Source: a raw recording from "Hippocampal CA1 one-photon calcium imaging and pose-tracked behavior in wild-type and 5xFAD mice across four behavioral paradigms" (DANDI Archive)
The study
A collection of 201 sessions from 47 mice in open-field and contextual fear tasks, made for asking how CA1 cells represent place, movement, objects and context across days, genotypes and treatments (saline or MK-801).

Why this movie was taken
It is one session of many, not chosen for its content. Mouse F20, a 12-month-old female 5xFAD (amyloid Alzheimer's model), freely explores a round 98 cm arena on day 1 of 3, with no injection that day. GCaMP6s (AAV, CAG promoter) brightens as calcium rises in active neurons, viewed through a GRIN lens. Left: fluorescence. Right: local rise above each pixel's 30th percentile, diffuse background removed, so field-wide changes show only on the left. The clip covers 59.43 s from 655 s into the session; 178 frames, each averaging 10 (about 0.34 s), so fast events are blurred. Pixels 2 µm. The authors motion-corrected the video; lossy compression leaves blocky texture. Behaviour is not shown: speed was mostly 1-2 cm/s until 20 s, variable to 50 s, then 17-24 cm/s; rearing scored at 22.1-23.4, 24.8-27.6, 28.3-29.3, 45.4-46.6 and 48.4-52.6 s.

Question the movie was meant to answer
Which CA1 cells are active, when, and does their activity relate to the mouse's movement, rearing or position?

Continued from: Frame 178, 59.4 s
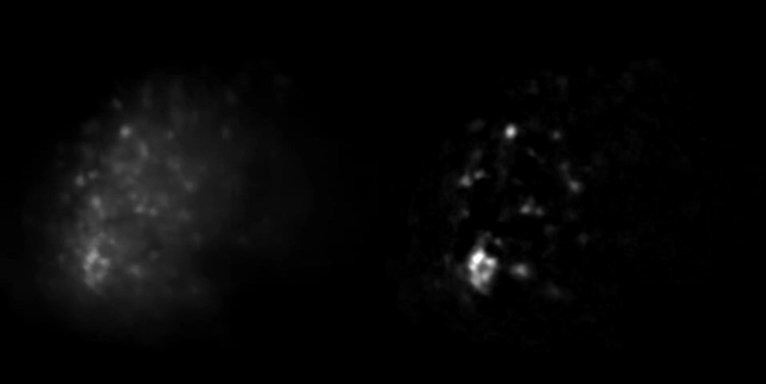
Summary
CA1 neurons fire sparsely under CA3 and entorhinal input and local inhibition; GCaMP6s reports this firing as calcium rises that fade over seconds. Two patterns overlapped here. Separate cells lit in changing, staggered sets throughout: a string at 0.3-1.7 s, pairs at 20.5-22.5 s, and scattered groups near 25-26, 29-32, 42-44 and 52-55.4 s. Dense local groups also surged. The largest began left of centre by 7.7 s while the mouse was nearly still by the wall, rose together by 9.4 s, extended along its lower side at roughly 20-25 µm/s, stalled near 12.4 s and then receded. It was still clearly raised at 22.5 s, and only weak soma-sized spots remained by 35.9 s. A smaller, branched surge above it rose from 32.2 s, peaked near 33.6-33.9 s and cleared in place. A third, weaker so far, formed below the old patch from 56.4 s during fast running and was still climbing at the end. None filled the field.

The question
Partly. The movie shows where and when local sources were active, although overlap, clipping and blur prevent a reliable cell count, and cell type is uncertain. Rearing was not a consistent trigger: a scattered group rose during the second bout (24.8-25.9 s), but the first and fourth brought little recruitment, the third was followed by a set starting at its end, and the fifth was preceded by an onset at 48.0 s. The fifth bout was scored while mean speed was 17 cm/s from 50 s, so it is doubtful as rearing. Nor did the rate of new onsets follow speed: staggered sets appeared during near-stillness as well as running, and surges began in both. Position is known only as a zone. Some sets came near zone changes: after leaving the wall (28.3 s), before regaining it (44.9 s), on leaving it again (about 49 s), and while running from centre to wall (52.5-53.8 s). Others, and the largest surge, came with the mouse nearly still in one zone. One minute offers too few repeat visits to test place tuning.

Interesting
1. Confined calcium surges (7.7-13, 32.2-33.9, 56.4-59.4 s). The first one's speed is close to the 5-25 µm/s reported for local calcium waves in hippocampus after viral GCaMP expression, which also held plateau-like calcium and occurred in wild-type mice [PMC11265795]. Those used a synapsin promoter, not CAG. A wild-type mouse in this dataset (F37) shows a similar local, slowly clearing surge, so amyloid is not required; focal hyperexcitability linked to 5xFAD could still add to it. I am fairly confident that the first two are local and self-limited, and moderately inclined toward an expression-related wave; the cause is open. Counting surges across all wild-type and 5xFAD sessions, lower virus doses and field-potential recording would help.

2. Slow clearance without nearby silencing. The first patch dimmed in place for over 20 s, and the second surge's core took about 8 s to lose half its rise, while cells beside the first patch began new rises (13.8-15.8 s). A single cell inside the old patch was active again at 42.3 s. This could mean residual firing, impaired calcium extrusion or indicator saturation, and it argues against spreading depolarization. I am confident about the persistence, not the mechanism. Two-photon imaging with a lower-affinity indicator and electrophysiology would test it.

3. A loop of active sources around a dimmer centre (59.4 s). The centre could be silent, unlabelled or out-of-focus cells, or a plaque with hyperactive neighbours; no distinct dark spot was visible there before, which makes a large vessel less likely. My confidence is low, since it is seen once. Imaging a plaque dye and a vessel dye, or registered histology, would distinguish these.

